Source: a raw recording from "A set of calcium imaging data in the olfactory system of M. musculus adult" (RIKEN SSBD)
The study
The authors use in vivo two-photon GCaMP imaging in adult mice, from sensory neurons to mitral/tufted cells, to compare activity during nasal airflow (natural breathing, artificial sniffing or continuous flow) and during odors at several dilutions.

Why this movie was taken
It is one trial of a series pairing benzaldehyde or valeraldehyde with periodic or continuous airflow. Here the odor is benzaldehyde 1:100 with periodic airflow, one artificial sniff per 0.6 s (all inferred from labels, the sniff period also from the series' signals). The tissue is olfactory bulb, probably mitral/tufted dendrites in glomeruli (inferred); GCaMP variant and genotype are not given. Both panels show the same 509 x 24 µm strip, 0.66 µm per displayed pixel. Top: fluorescence in gray. Bottom: change from the 47-52 s mean, blurred by 4 µm: black none, red +30%, yellow +80%, white +150% or more, blue -25%, cyan -50%. 207 frames, 0.106 s apart, each averaging 3 scans, cover 47.0-68.8 s of a 76 s recording. Odor onset was not recorded; about 54 s is an estimate, and offset is unknown. Motion, bleaching and detector offset are uncorrected.

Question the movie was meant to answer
Does calcium signal along the strip change during odor and pulsed airflow, and if so where, when and in what temporal pattern?

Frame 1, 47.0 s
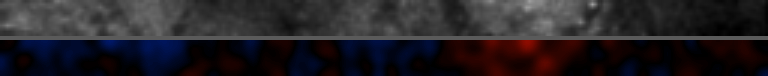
This strip crosses the mouse olfactory bulb, where each glomerulus gathers the axons of sensory neurons that express one odorant receptor. Those axons release glutamate onto mitral and tufted cell dendrites, while local interneurons shape the output. GCaMP brightens when calcium enters active neurites, here probably mitral/tufted dendrites. The resting fluorescence forms brighter neuropil patches separated by dimmer gaps, as expected if several glomeruli lie side by side, though their borders are uncertain.

Air drawn through the nose delivers odorant in pulses, and other work shows that airflow alone can excite some sensory neurons mechanically [PMC8007577]. The trial asks how benzaldehyde changes activity already paced by an artificial sniff every 0.6 s.

At this moment, before the estimated odor onset, the bulb is not uniformly quiet. One patch roughly 80 µm wide, about the size of a mouse glomerulus, sits slightly active, about 5-10% above its own 47-52 s mean, while the rest of the strip shows only weak, scattered deviations, including a slight dip in a small area far from it. The patch may have been caught near the peak of an airflow-driven calcium transient. Spontaneous activity or tissue motion could also explain so small a change; repetition at the sniff period would favor airflow.

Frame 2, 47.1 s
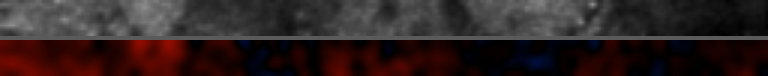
Calcium is not rising and falling together along this stretch of bulb. In one 0.1 s step, the patch that was active falls to about its own mean or slightly below. Meanwhile the neuropil at the far end of the strip, about 120 µm across and including the small area that had dipped, climbs to roughly 8-12% above its mean. The middle region between the two rises more weakly, by about 5%.

Each change spans about a glomerulus or more, so glomerular units may be peaking at different phases of the airflow cycle. In other work, glomeruli differ in their latency and phase within a sniff, reflecting both when their sensory axons fire and local inhibition. That is only a guess here, since one exchange cannot establish a rhythm. The swings are also small and quick for GCaMP, so tissue motion or noise may contribute. The same order recurring about every 0.6 s would support airflow pacing.

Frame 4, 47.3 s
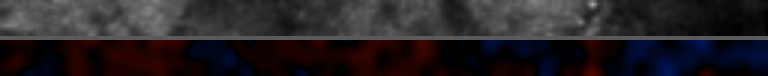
The neuropil at the far end of the strip completes a brief calcium-like rise that is shared with the middle region. Both are raised together at 47.2 s, the far end by roughly 10-15% and the middle by just under 10%, then both fall to within about 5% of their means by 47.3 s. The two regions therefore rise and fall in step, without a visible phase difference, whereas the early-active patch sits slightly below its mean at their peak. The odd one out is the patch.

One possibility is that a puff of airflow drove sensory axons, and dendritic calcium fell as glutamate release ended and local inhibition acted. Losing most of the signal in about 0.1 s is quick, though not impossible for a fast variant, since GCaMP6f can decay in about 150 ms [PMC7378796]; the variant here is unknown. The bright specks hold position and brightness, which argues against a large shift sideways or in depth. The dip in the dimmest tissue, at the opposite end, is weak evidence for inhibition because its low baseline exaggerates noise.

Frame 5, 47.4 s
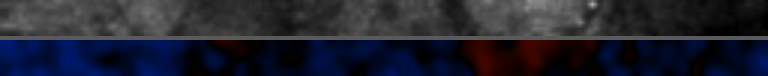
The early-active glomerulus-sized patch is gaining calcium again while the rest of the bulb strip is losing it. The patch rises from about its mean to roughly 5% above, as the far-end neuropil moves from slightly above its mean to about 7% below and the middle region falls to about 4% below. This brings back the opposition between patch and far end seen at the start, so the two probably do run at different phases.

If airflow is pacing them, sensory input may be reaching the patch's mitral/tufted dendrites while the other regions sit in the trough between puffs. That trough need not mean inhibition, because the reference mean includes the peaks. The return comes about 0.4 s after the patch was first seen active, so a 0.6 s rhythm would require its peak still to come, unless its earlier peak fell before the first frame. Opposite changes rule out a uniform brightness shift, but uneven movement in depth could still contribute.

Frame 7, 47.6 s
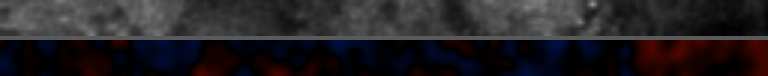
The far-end neuropil reaches a trough and recovers, while the early-active patch passes its second, slightly weaker peak. The far end sinks to roughly 10-13% below its mean at 47.5 s, then returns to about its mean by 47.6 s. The patch stays about 5% up through 47.5 s before losing its signal. The far end's trough follows its peak by about 0.3 s, half a 0.6 s cycle, which fits airflow pacing. The patch's earlier high was already under way at the first frame, so the interval of about 0.5 s between its highs is a minimum and can fit the same rhythm in opposite phase. If airflow is the driver, sensory axons may be starting to excite far-end dendrites again, and a rise above the mean around 47.7-47.8 s would support that.

The dim tissue beyond the patch now rises about 5-10% across some 90 µm. That breadth argues against speckle noise alone, but its low baseline makes a small absolute change look large, so movement in depth or stray fluorescence remains as plausible as a late-phase glomerulus.

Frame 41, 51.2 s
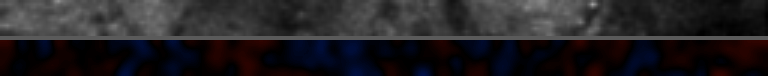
The far-end neuropil is completing an airflow-like cycle without a lasting change in baseline, so the bulb is probably still in its pre-odor rhythm. It rose to roughly 8-15% above its mean at 50.7-50.8 s, sank about 10-13% below by 51.1 s, and is now near its mean, as at 47.6 s. The peak and trough both fall about 3.6 s after those seen near 47.2 and 47.5 s, matching six 0.6 s sniffs.

The middle region follows at about half the size and without delay. The early-active patch runs opposite, a few percent above its mean in most far-end troughs, so its slightly larger high at 47.0 s fits the phase of a weak, variable response to airflow.

Each puff may drive sensory-axon glutamate release onto far-end dendrites, through mechanosensation or background odor. The swing covers the whole breadth of the far-end neuropil, and the bright specks beyond the patch keep their place and brightness through it, so airflow-locked tissue motion is unlikely to be its main source, though a small contribution remains possible.

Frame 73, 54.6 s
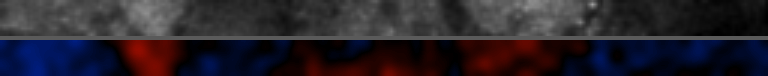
A roughly 40 µm bright lobe within the far-end neuropil has broken from its neighbours' airflow cycle, perhaps because mitral/tufted dendrites there are starting to receive odor-driven sensory input. The whole far end first cycled on schedule, to about 10-15% below its mean at 54.1 s, about 10% above at 54.3 s and near its mean by 54.5 s. Now the neighbours sink about 7% below, as the rhythm predicts, while the lobe rises about 12% above when it should be in its trough. The middle region, which normally dips here too, also stays just above its mean. The timing suits the estimated onset, but one frame cannot establish an odor response; staying raised through the next trough would support it.

The early-active patch swings opposite the far end more strongly than around 51 s, reaching about 8-12% above its mean in several troughs from 51.7 to 54.1 s and rising to about 7% again now. This may be a variable late-phase airflow response, although airflow-locked depth motion could also produce opposing changes.

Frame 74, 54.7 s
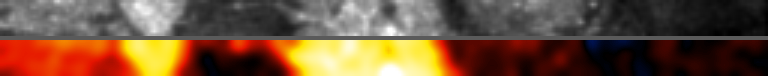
Benzaldehyde has probably reached the sensory neurons, and the bulb now answers with a patterned, glomerulus-scale calcium surge. Within one 0.1 s step, the middle region, until now a weak follower of the airflow cycle, jumps from near its mean to roughly 85-135% above across about 110 µm. The bright far-end lobe climbs from about 12% to 90% above, so its early break was probably the response's leading edge. Its neighbours swing from below their mean to roughly 25-45% above.

These rises are several times larger than the airflow swings, and the tissue between lobe and middle stays near its mean. That makes movement or a brightness shift an unlikely main cause. The likely source is synchronous glutamate release from axons whose receptors bind benzaldehyde, onto mitral/tufted dendrites.

The early-active patch barely changes, staying about 7-8% above its mean, and the dim tissue beyond it is still flat. The first odor-driven input is therefore selective for some glomeruli, either because the others lack a sensitive receptor or because theirs responds later. Repetition about 0.6 s later would show that sniffs pace the odor response.

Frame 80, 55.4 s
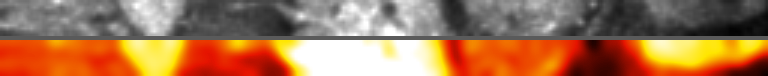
The benzaldehyde response is now repeating with the sniffs, and it reaches different glomerular territories at different phases. The middle region reaches about 150% or more above its mean at 54.8-54.9 s, ebbs to about 90% by 55.3 s, then rebounds to that level at 55.4 s, about 0.6 s after the first surge. The far-end lobe dips and rebounds with it, while its neighbours, which reached about 100% on the first sniff, recover less. Each sniff probably renews sensory-axon glutamate release. Incomplete decay, from GCaMP kinetics or continued firing, keeps the trough raised.

The early-active patch rises mainly from 55.0 s, reaching about 60% at 55.1-55.3 s while the middle ebbs, then falls. This strengthens the late-phase reading; slower receptor input or release from inhibition could explain the delay.

The dim tissue beyond the patch brightens from 54.8 s, peaks near 115% around 55.0-55.1 s and eases to about 95% without yet dipping between sniffs, so its input is smoother than the middle's. Its sharply bounded rise, visible in raw fluorescence, makes it more likely a real odor-responsive glomerulus than stray light, though its low baseline inflates the percentage.

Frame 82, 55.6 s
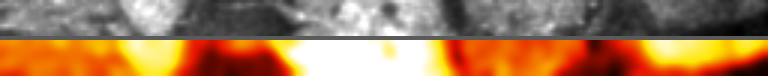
The second sniff-paced odor cycle is now turning over, with the bulb's territories trading phase as before. Far-end neuropil around the bright lobe climbs from roughly 45% to 60% above its mean at 55.5 s, then eases slightly, while the lobe reaches about 110-120%. The neighbours thus regain only about 60% of their first-sniff peak while the lobe fully regains its own, so their response weakens after the first sniff, probably through adaptation of their sensory input or inhibition. The middle region stays near or above 150%, where the scale saturates and hides its peak.

The early-active patch bottoms at about 35% at 55.5 s and rises by 55.6 s, roughly 0.6 s after its previous rise began, which supports a late-phase response to each sniff. The dim tissue beyond it stays at about 90-95%, falling only slowly.

The dark tissue between lobe and middle drops from about 30% to 10-15% while both neighbours stay high, so simple light spill does not explain it. Decay of a late-phase signal, local inhibition or airflow-locked motion could, and its low baseline exaggerates the change.

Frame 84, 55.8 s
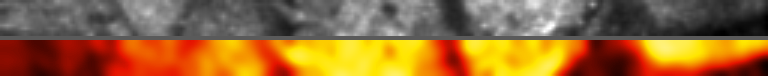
Calcium is passing from the early-phase to the late-phase territories as the second benzaldehyde sniff runs down. In about 0.2 s the far-end lobe falls from roughly 110% to 40-45% above its mean, its neighbours from about 50% to 15%, and the middle region from about 150% to 80%. Sensory-axon glutamate release onto these dendrites is probably waning between puffs.

The early-active patch climbs to about 75-80% and levels off, roughly 0.6 s after its last peak, which further supports late-phase, sniff-locked input. The dark tissue between lobe and middle rises with it, from about 15-20% to 60%, and brightens in raw fluorescence too. Its earlier drop was therefore more likely the end of a late-phase response than local inhibition, though its low baseline inflates the percentage.

The lobe's fast loss still leaves room for some airflow-locked movement in depth. The dim tissue has eased from about 95% to 80%, a slow decline from its first-sniff peak that suggests its input is weakening rather than steady.

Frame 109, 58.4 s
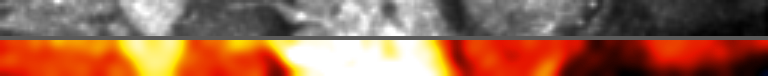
Benzaldehyde still drives the bulb with each sniff, but its glomeruli are changing over successive sniffs in different directions. The far-end lobe still reaches about 105-110% above its mean and the middle region about 150% or more, while between puffs the middle now ebbs to roughly 60%, deeper than its earlier 80-90%. The lobe's neighbours hold peaks of about 45% and fall back to within about 5-10% of their mean. The dim glomerulus-like tissue drops from near 80% to about 30-50%, and now carries weak late-phase pulses on its falling baseline.

The dark tissue between lobe and middle does the reverse: its late-phase peaks grow from about 60% to just over 70%, while the early-active patch holds steady near 65-70%. Both peak as the early-phase regions bottom out.

Since pulses persist elsewhere, loss of the odor is unlikely. In other work, glomeruli given the same odor show either adapting or facilitating glutamate input across inhalations [PMC8059884], and both seem to occur here. Fading and growth side by side argue against bleaching or a uniform drift in depth. Stable opposite phases favor distinct input timing, though shaping by local inhibition remains possible.

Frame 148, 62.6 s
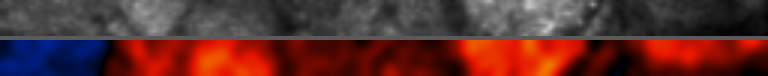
Benzaldehyde drive to the bulb stops abruptly, probably because the odor ends, and one glomerulus surges at the stop. The lobe and middle pulse strongly up to 60.3 s, the tenth sniff of the response, then miss the pulse due near 60.9 s; by 61.2 s both lie within 10% of their means. The lobe's last odor pulse was undiminished, so sensory adaptation is a poor explanation, and a second trial on this field stops at the same moment.

The dark tissue between lobe and middle does the opposite. This rounded, 55 µm, glomerulus-like unit had grown to about 85-90% in its late phase, and now climbs to about 130% at 60.7-60.9 s before falling to about 40% by 61.2 s. Release from inhibition by its active neighbours is a possible cause; other work finds mitral/tufted ensembles that respond after odor offset [PMC13066794].

The sniff-locked rhythm continues from an altered baseline. The patch keeps its phase through the missed pulse, dipping to about 18% at 61.0 s and peaking near 50% afterwards, so its dips do not depend on strong pulses next door. From 61.5 s the lobe rebuilds to about 60-65% and the middle peaks at only 30%. The lobe's neighbours cycle between their mean and 13-14% below, having lost their upswing more than deepened their trough. The dark tissue now peaks around 62.0-62.1 s, about with the lobe rather than the patch.

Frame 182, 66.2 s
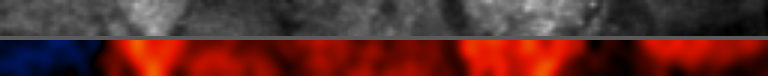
The bulb has settled into a persistent, region-specific state, with one glomerular territory still strongly paced by the sniffs. The far-end lobe cycles from about 15% to 75% above its mean, having grown from about 65% at its 62.1 s peak and then held steady, while the middle region still peaks near 25-30%. That lobe swing is more than twice its pre-odor one, so the lobe has not simply returned to its airflow response.

A lobe response that grows after the odor drive stops, and then does not decline, is hard to explain by odor gradually clearing from a high-affinity receptor. A boosted airflow response, in its sensory input or in the local circuit, fits better, though steady residual odor is possible. The lobe gains its signal over about 0.2 s and loses it over roughly 0.3 s, compatible with a burst of glutamate release followed by calcium decay.

Its neighbours' peaks are creeping back, to about 7% above their mean, while their troughs stay near -12%, about as deep as before odor, so little lasting inhibition remains there. The dark tissue between lobe and middle fades from about 50% to 20%. The early-active patch keeps its opposite phase, peaking near 40-50%.

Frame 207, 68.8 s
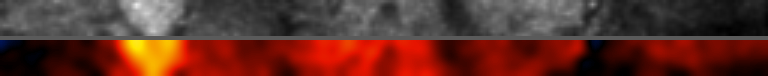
Sniff-locked calcium activity persists to the end without a return to the pre-odor pattern, so the bulb still shows a lasting, uneven effect of the odor trial. The lobe swings from about 13% to 70% above its mean, much as around 66 s, with the middle region in step at about 10-30%. The early-active patch keeps the opposite phase, reaching about 40% while the lobe is near its trough, which fits separately timed input or inhibition.

The lobe's neighbours have regained nearly their pre-odor swing, from about 10% below their mean to 9% above, so their missing upswing has largely recovered. The dark tissue between lobe and middle holds near 15-30% with small rises at both phases, some with the lobe and some with the patch, so no single phase dominates there any longer.

The steady place and brightness of the bright specks argue against large airflow-locked tissue sway. The persistent lobe rhythm, long after the abrupt loss of odor drive, favors an altered airflow response, though lingering odor at the receptors is not excluded.

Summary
In the olfactory bulb, sensory axons bearing the same receptor converge on a glomerulus and excite mitral/tufted dendrites, the probable source of this GCaMP signal. Before odor, far-end neuropil cycles about 10-15% either side of its mean at the 0.6 s sniff period. The middle follows in step at half that size, while the early-active patch runs weakly in opposite phase. At 54.7 s benzaldehyde probably reaches the sensory neurons: the middle jumps to about 85-135% and the bright lobe to 90%. The patch follows mainly from 55.0 s, peaking as the middle ebbs, and each sniff renews this early-late sequence.

Over ten sniffs the lobe stays near 105-115% and the patch near 60-80%, while the lobe's neighbours weaken after the first sniff and the dim tissue fades. The dark tissue between lobe and middle instead grows from about 40% to 90%. After 60.3 s the middle and lobe abruptly miss their next pulse, and this dark tissue surges to about 130% at 60.7-60.9 s. The odor probably ended here. From 61.5 s the middle pulses at only about 30%, while the lobe regrows to 70-75% and keeps pulsing to 68.8 s.

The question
Yes: calcium signal changes along the strip with both airflow and, probably, odor. Regions, timing and rhythm are clear. The middle and lobe surge at 54.7 s, then the dim tissue and patch within about 0.3 s. Pulses repeat every 0.6 s, with middle and lobe in one phase and patch and dark tissue in the other. The strong phase lasts about 6 s and ends within one sniff. A second trial on this field has the same onset, end and late surge, and two continuous-airflow trials respond for a similar time but lack the pre-odor rhythm. That favors odor offset over adaptation and pulsed air as the pacemaker, although stimulus times are unrecorded. The cause of the uneven aftermath at 61.5-68.8 s is unresolved, and uncorrected motion may shape the smallest swings, although bright specks stay steady.

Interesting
1. The patch keeps an opposite phase to the lobe before, during and after odor, even when the lobe and middle miss their pulse near 60.9 s. Later sensory input, or inhibition tied to airflow rather than to the neighbours' odor response, could explain this. Mitral and tufted cells also differ in baseline sniff phase [PMC7378796]. I am confident of the timing, not the cause. Test by changing sniff period, imaging axon terminals and the two cell types separately, and blocking local inhibition.

2. The lobe misses one pulse at the end of the odor response, then regrows to 70-75% and holds there, far above its pre-odor swing. A boosted airflow response fits better than odor clearing, which should decline. The aftereffect recurs in the second trial; its cause is unknown. Test with a recorded odor trace, longer recordings and airflow-only trials.

3. The dark tissue strengthens sniff by sniff and peaks just when its neighbours stop. Facilitating input plus release from inhibition at odor offset could explain both; mitral/tufted offset responses are known elsewhere [PMC13066794]. The event recurs in the second trial, so I am confident of it, less so of the mechanism. Test by varying odor duration, blocking interneurons, and comparing glutamate input with dendritic calcium.

